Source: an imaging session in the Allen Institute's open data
# Eye movements revive the response to a repeated picture in deep visual cortex

A mouse watches one picture flash over and over, and the excitatory cells of its primary visual cortex soon respond only weakly. Then, during a blank between two flashes, its eye jumps. The same picture returns, and the cells answer with about two thirds of the activity they would give to a different picture. In this session, a surge much like the one that marks a changed picture followed the animal's own eye movements.

The same cells held a second surprise. While the mouse ran, about one cell in eight fired after a particular picture had vanished, each at its own delay, so that the blank carried a trace of what had just been seen. When the mouse stopped, these cells fired only about a fifth as often, and the surrounding tissue showed a faint, slow ringing instead. How this cortex treats a well-known picture depends heavily on what the eyes and legs are doing.

## The circuit and the experiment

Primary visual cortex (V1) receives the retinal image by way of the thalamus. Each of its excitatory cells responds to certain patterns in a small part of that image. The cells described here lay 375 µm below the surface, around the border of layer 4, the main thalamic input layer, and layer 5, a major output layer. The layer is inferred from depth alone.

The mouse, a 118-day-old female from the Allen Institute's Visual Behavior project, carried the calcium indicator GCaMP6f in its excitatory neurons. Two-photon imaging followed 130 usable cells at 31 frames per second. "Activity" below means the summed size of detected calcium events, which mostly reflect bursts of spikes. Because small signals escape detection, events give larger ratios than the fluorescence itself, and both are quoted for the main effects. Ranges in brackets are 95% confidence intervals.

The mouse had been trained to lick for water when a repeating picture changed, and had seen these eight natural images in 19 earlier sessions. This was its first passive session, with the spout withdrawn. For an hour, images appeared for 250 ms, separated by 500 ms of grey. The image changed 357 times, typically after 12 flashes, and 201 flashes were omitted. Five minutes of grey screen came before and after, and ten repeats of a 30-second film ended the session.

The head-fixed mouse ran during 25% of flashes, at a median of 22 cm/s, and was still during 68%. Running bouts were scattered through the hour. Cells reached half of their initial rise about 90 ms after image onset in every quarter of that hour.

## A few cells stand for each image

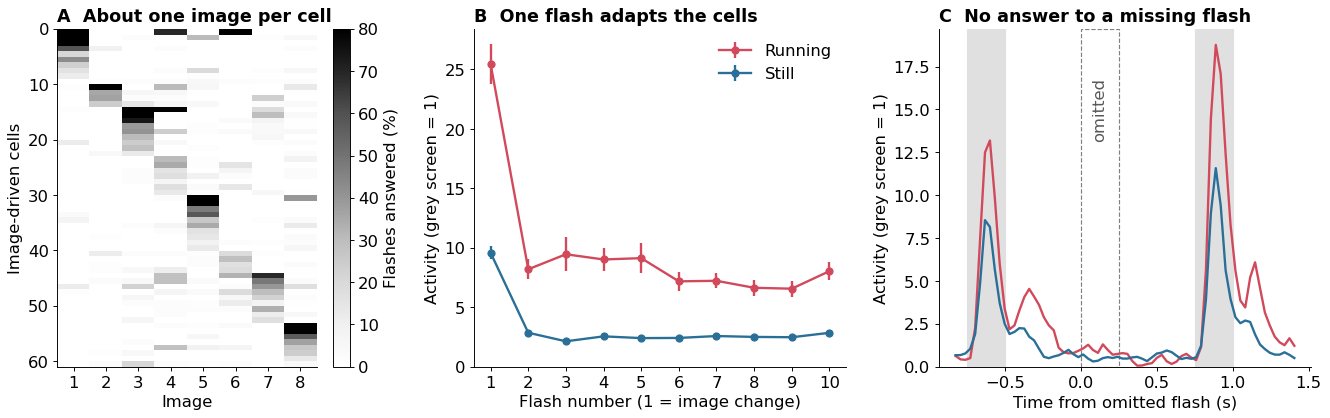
*A: how often each image-driven cell answered each image during running, on trials not used to order the rows. B: population response through a series of repeats. C: activity around an omitted flash; shading marks images. The flash before the omission was sometimes a changed image, which raises its average.*

Of the 130 cells, 61 were image-driven: they preferred some images beyond chance and answered their best one on more than a tenth of flashes, in running or in stillness. In 46 of them, no second image reached half the best response. An average flash evoked events in only 2.3 cells when the mouse was still and 4.9 when it ran. These few cells were informative. Their events identified which of the eight images was showing on 60% of held-out flashes in stillness and 92% during running, where chance is 12.5%. The fluorescence, which includes weaker responses, did better still, at 88% and over 99%.

The median cell produced two events a minute during the images and 0.4 a minute on the grey screen. Fifteen cells supplied half of all activity.

Most quiet cells were nonetheless visual. Of 60 cells that responded dependably neither during nor after the images, 42 fired at repeatable moments in the film (29 in the seven showings with almost no running). Narrow tuning is one likely reason for their silence, since eight still pictures may not contain what a given cell needs. Repetition is another: 26 of the 60 answered some image on about 15% of its first flashes, but on only 1% of its repeats.

## One flash is enough to adapt the cells

The first flash of a changed image evoked 3.6 times the activity of a later repeat (3.3–3.9; 2.3 times in fluorescence). Nearly all of the decline came between the first and second flashes. The proportion was similar during running and stillness, 3.2 and 3.9.

No cell responded significantly to an omitted flash. The flash after an omission, however, evoked about twice the usual response, and 1.6 times that to a repeat just before the omission, as if an extra 750 ms of rest undid part of the adaptation. This is how depressing synapses behave: use weakens them and rest restores them. Hu and colleagues (2021) showed that a network with such synapses can solve this task and resembles mice more closely than one that relies on sustained firing. Activity during omissions is known chiefly from VIP inhibitory cells (Garrett and colleagues, 2020), which were not labelled here.

The mouse still noticed the changes, although nothing was at stake. When running, it slowed by 6.6 cm/s about a second after a change, compared with 2.0 cm/s at arbitrary moments. This may be a remnant of its trained response.

## After a saccade, the response returns

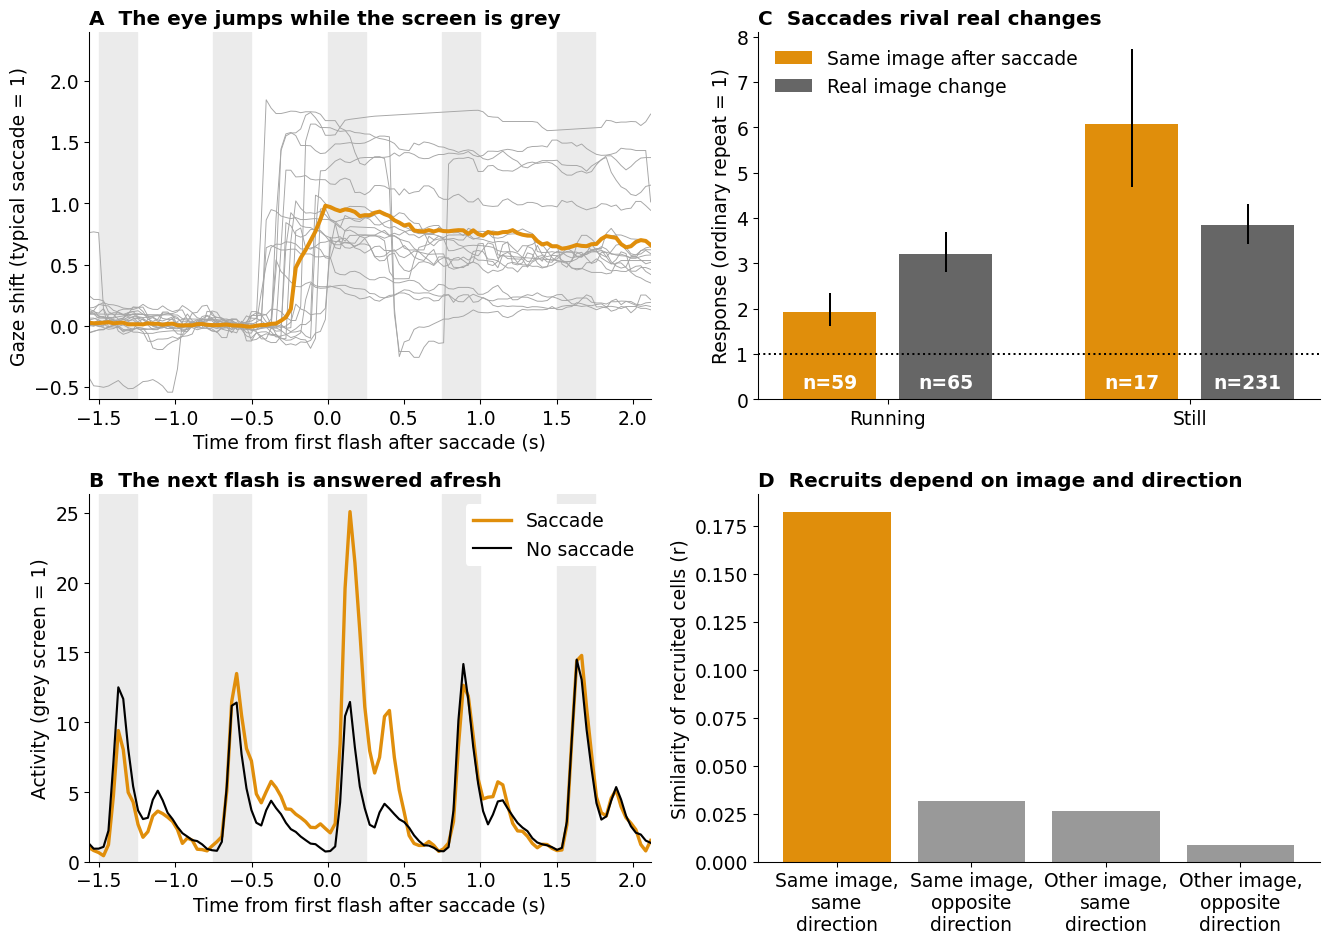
*A, B: gaze and population activity around saccades made between two flashes of the same image; shading marks images. C: responses relative to repeats matched for image, speed and pupil size, with 95% intervals. D: similarity between pairs of post-saccade responses, among cells that do not usually answer the image.*

The mouse made rapid horizontal eye movements, or saccades, about 7.5 times a minute when running and 1.4 times a minute when still. Ninety-one fell in the blank between two repeats of an already adapted image. They form a natural experiment. The picture never swept across the retina, but simply reappeared in a new place on it.

That flash evoked 2.4 times the activity of repeats matched for image, running speed and pupil size (2.0–2.9; 1.6 times in fluorescence). The number of active cells rose from 3.3 to 7.5. The response amounted to 69% of that to a real image change in a similar behavioural state (58–81%). The enhancement was 1.9-fold during running and 6.1-fold after the 17 saccades made in stillness.

Saccades seldom came alone. About 70% of those in running came as the mouse sped up, and more than half of those in stillness came as its pupil widened. Against repeats with similar acceleration and dilation, the enhancement was smaller but clear: about 2-fold overall, 1.6-fold in running and between 3- and 4-fold in stillness.

Three observations fit the idea that the shifted image reached inputs that had not yet adapted, although the first two would also fit a brief rise in excitability. First, the effect wore off as adaptation to a new image does. By the next flash the response was down to 1.2 times normal, although the eye had kept about 90% of its displacement. The new direction of gaze was not simply a better one: against ordinary repeats seen from the same eye position, the enhancement was still 2.2-fold.

Second, the extra activity needed a picture. It was time-locked to the flash, and the response to saccades on a plain grey screen could account for less than a fifth of it. On the seven occasions when the flash after a saccade happened to be omitted, the cells stayed quiet.

Third, fresh cells joined in, and they were specific ones. Cells that did not usually answer that image supplied 56% of the extra activity, much as they did after a real change (46%). When the mouse sped up or its pupil widened without a saccade, they supplied less than a fifth. The recruits resembled one another across saccades that shared both image and direction (correlation 0.18), but hardly at all if either differed (0.03 or less), as expected if they depend on where the picture lands. Even so, the population did not mistake one picture for another: image identity remained readable on 88% of post-saccade flashes.

Retinal displacement is probably not the whole explanation. Responses were already 1.4 times normal on the flash before the saccade. Brief pupil dilations without any saccade came with 1.8-fold responses in the still mouse. Saccades late in the blank tended to be more effective than early ones (3.1-fold against 1.7-fold), and larger saccades were not reliably more effective once timing and running were allowed for. The best reading is that a release from position-specific adaptation combines with a short rise in excitability around the movement. Shifting the picture while the eye stays put would separate the two.

If that reading is right, the memory held in adaptation is a memory of the retinal image. A downstream area that treated any surge of V1 activity as a change in the world would be misled by the mouse's own eyes.

## A few cells report the saccade itself

The same patch of cortex contains a signal that could prevent that error. After 60 saccades on the long grey screens, population activity briefly rose 2.6-fold, and seven cells, 5% of the total, responded repeatedly. Some were sharply directional. One fired after 19 of 21 saccades in one direction and only 1 of 39 in the other. It kept this preference during the images, firing after 59 of 82 and 20 of 131. Saccades in its preferred direction came mostly when the mouse was not running, and the opposite ones when it was, but the preference held in both states.

Miura and Scanziani (2022) showed that mouse V1 receives a non-visual, direction-specific saccade signal from the pulvinar nucleus of the thalamus. King and colleagues (2023) found grey-screen saccade responses in about 5% of visual cortical cells, more often in deep than in superficial excitatory cells. A pulvinar source is therefore plausible here. But the edges of the screen also move on the retina during a saccade, so a visual cause remains possible.

## Running multiplies visual responses

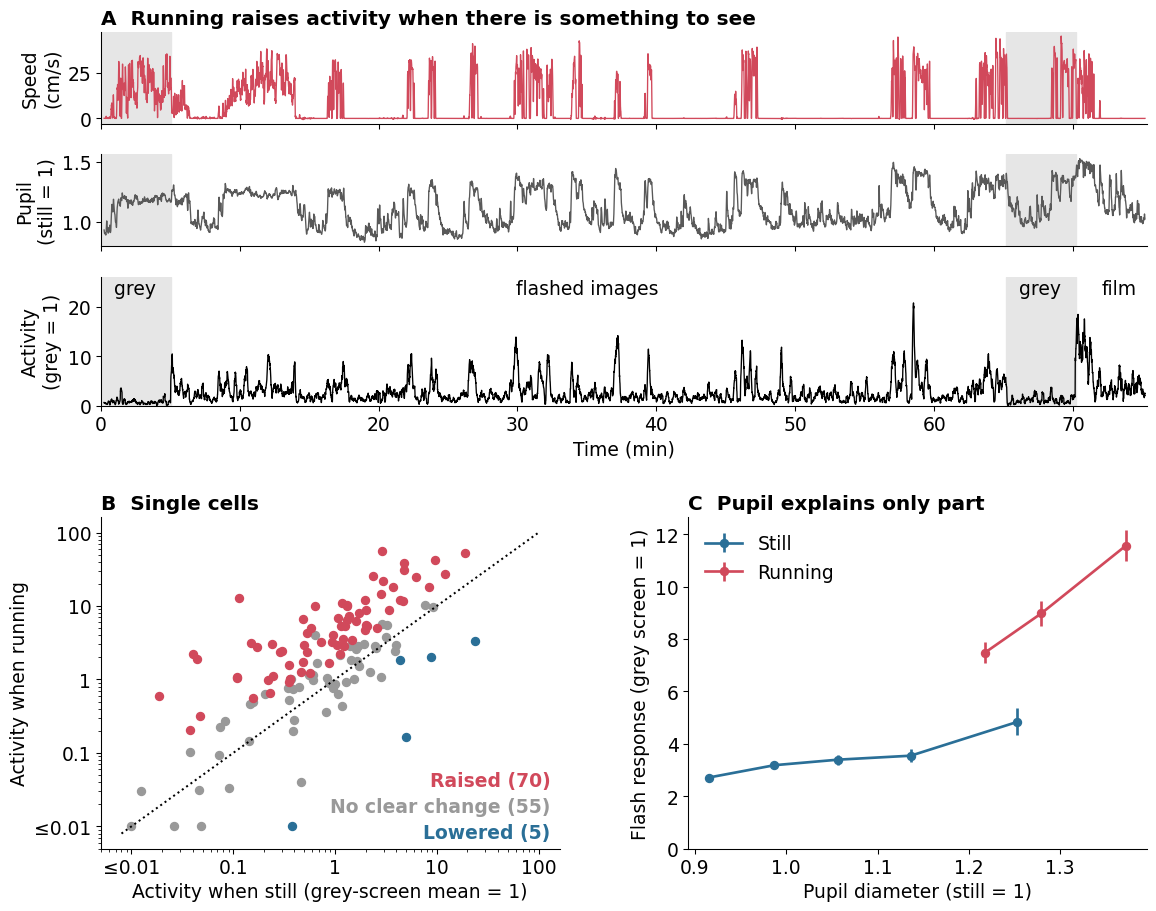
*A: the whole session. B: each cell's activity during the hour of images; the dotted line marks equality. C: flash responses at different pupil sizes.*

Running raised the response to a flash 2.8-fold (2.5–3.2; 1.8-fold in fluorescence). It did little without a picture: away from saccades, the factors in the two grey-screen periods were 1.3 and 1.0. Running thus acted mainly as a gain on visual input. This agrees with Pakan and colleagues (2016), who found that excitatory cells largely ignore locomotion in darkness.

During the images, 70 cells were significantly more active in running and five were less active. The median image-driven cell produced an event on 30% of flashes of its preferred picture instead of 12%, while each such answer grew only 1.2-fold. This partly reflects weak responses growing large enough to detect, since even flashes without an event brightened these cells, and more so during running. Fifty of the 61 kept the same preferred image. Two of the five suppressed cells had a quite different habit, producing calcium elevations that lasted up to six or seven seconds while the mouse sat still.

Arousal, as read from the pupil, explained at most part of the gain. The pupil was 28% wider during running, and in stillness responses grew modestly with its size. At matched pupil size, however, running still gave a 1.8-fold advantage (1.3–2.5), and its advantage in fluorescence was undiminished. Within two seconds of a stop, responses had fallen by about half while the pupil remained wide. A fast signal tied to movement therefore seems to act on top of slower arousal. Acetylcholine release, changes in local inhibition and stronger thalamic drive are all candidates that this recording cannot distinguish.

The gain appeared in each third of the hour and was undiminished at matched eye position. The brain did shift during running, but the cells' resting brightness changed by only about 1%, and this change was only weakly related to their gain (rank correlation 0.22).

Because gain and adaptation roughly multiplied, a stale repeat seen while running evoked about three quarters as much activity as a real change seen at rest. Here is a second reason why total activity cannot signal change unless its reader also knows what the body is doing.

## During running, some cells carry the image into the blank

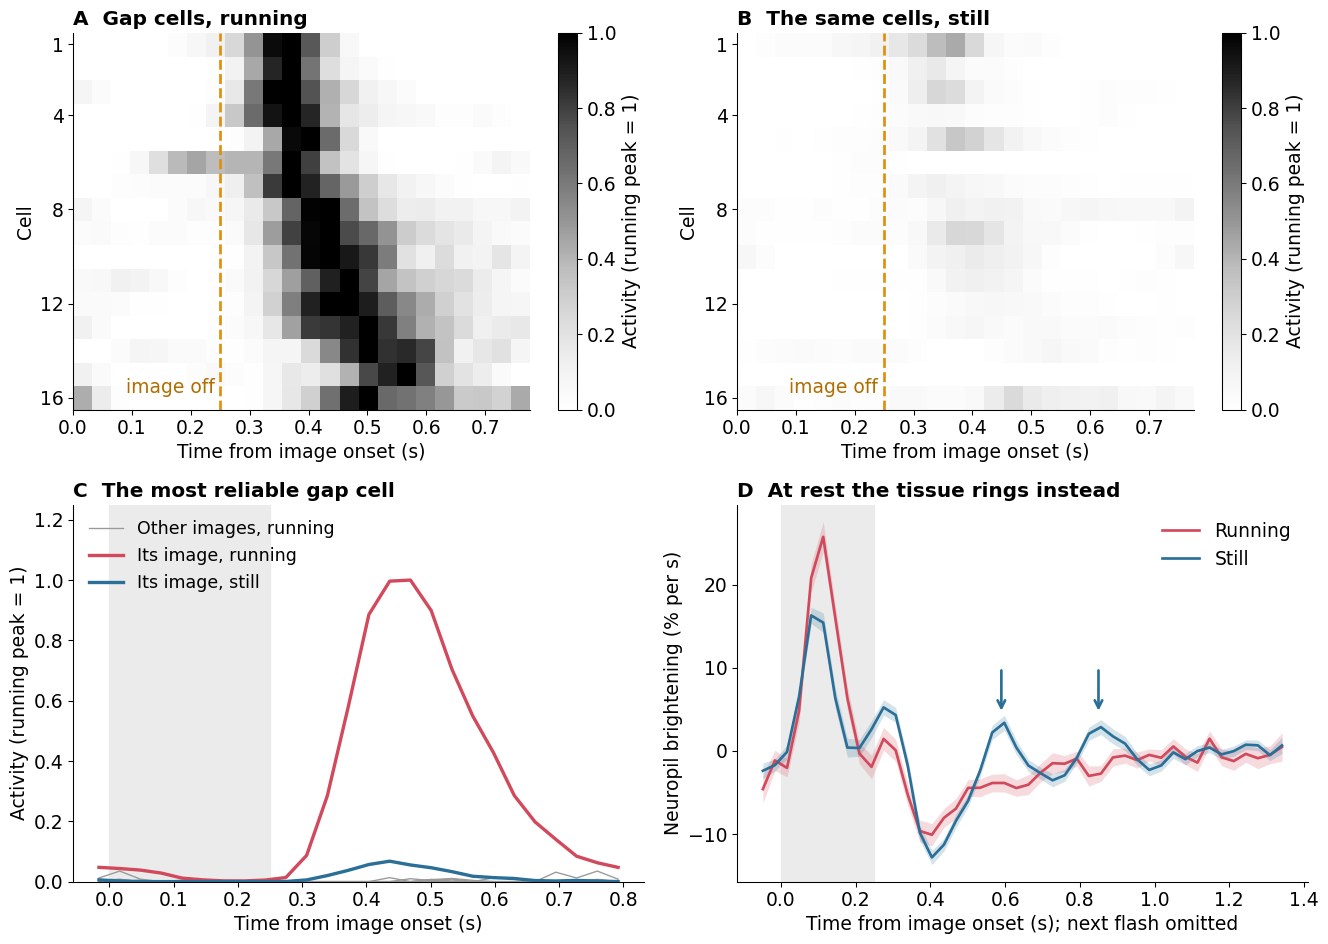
*A, B: the 16 gap cells after their preferred images, each scaled to its running peak. C: one example; shading marks the image. D: rate of brightening of the surrounding tissue, with arrows at the late waves seen in stillness.*

Sixteen cells, seven of which also counted as image-driven, fired mainly in the blank after their preferred image. These gap cells were selective: most followed just one picture, and three of the eight pictures accounted for 15 of the 16 preferences. Their activity peaked between about 90 and 320 ms after the image disappeared. Each cell kept its own delay, with a correlation of 0.83 between separate halves of the trials, so together they covered much of the blank.

They depended on running far more than the cells that fired during the image. The most reliable one fired after 97% of presentations of its picture during running and 20% in stillness. The group averaged 35% and 7%. With cells chosen evenly from both states and measured on separate trials, running raised gap responses 8.5-fold and responses during the image 3.1-fold. A wide pupil in a still mouse did not bring the gap cells back (9%), and matching eye position left the difference largely intact.

During running, events in the blank identified the preceding image 47% of the time. That fell to 22% without the gap cells, and was also 22% in stillness. The trace was short-lived and did not anticipate anything. When a gap cell's picture was due but omitted, the cell did not fire in the following blank (0 of 59 opportunities), and the image could no longer be identified (13%, or chance).

These cells therefore look like offset detectors, although with every flash the same length, a long-delayed response to onset cannot be excluded. One guess is that a particular picture inhibits them and they rebound when it ends. Another is that the return to grey is itself their preferred local change in brightness. Either input might seldom reach threshold without the added drive of running. Horrocks and colleagues (2024) found that locomotion makes V1 responses more sustained. In this session, running also strengthened a late part of the response, carried by later-firing cells. Whether the mouse uses this trace to compare successive pictures is unknown.

## At rest, the tissue rings

In stillness the blank held something else. The neuropil, the mesh of axons and dendrites between cell bodies, brightened again about 0.6 s after image onset, long after the picture had gone. When the next flash was omitted, a further wave appeared at about 0.85 s. The spacing corresponds to roughly 4 Hz. The waves were small, well under 1% of resting fluorescence, and were barely reflected in the events of the cell bodies.

Neither wave was detectable during running. The first also nearly vanished in the still mouse when its pupil was at its widest. The ringing therefore seems to belong to low arousal, whereas the gap cells followed locomotion itself.

Familiar stimuli are known to evoke oscillations near 5 Hz in mouse V1 (Gao and colleagues, 2021), and these waves may be their calcium counterpart. A rebound between thalamus and cortex is a reasonable guess at the mechanism. The evidence is thin, since only two late cycles were clear and no unfamiliar images were flashed for comparison.

## What this adds up to

These measurements come from one plane in one mouse, and the mechanisms are inferences. They describe a sparse population that keeps a dependable code for which picture is present, while the amount of its activity varies several-fold with repetition, eye movements and running. A changed picture, a saccade and a bout of running each came with a rise in the response of a broadly similar size. To learn that the world has changed, the rest of the brain would have to attend to which cells fired, or discount the movements it has just made.

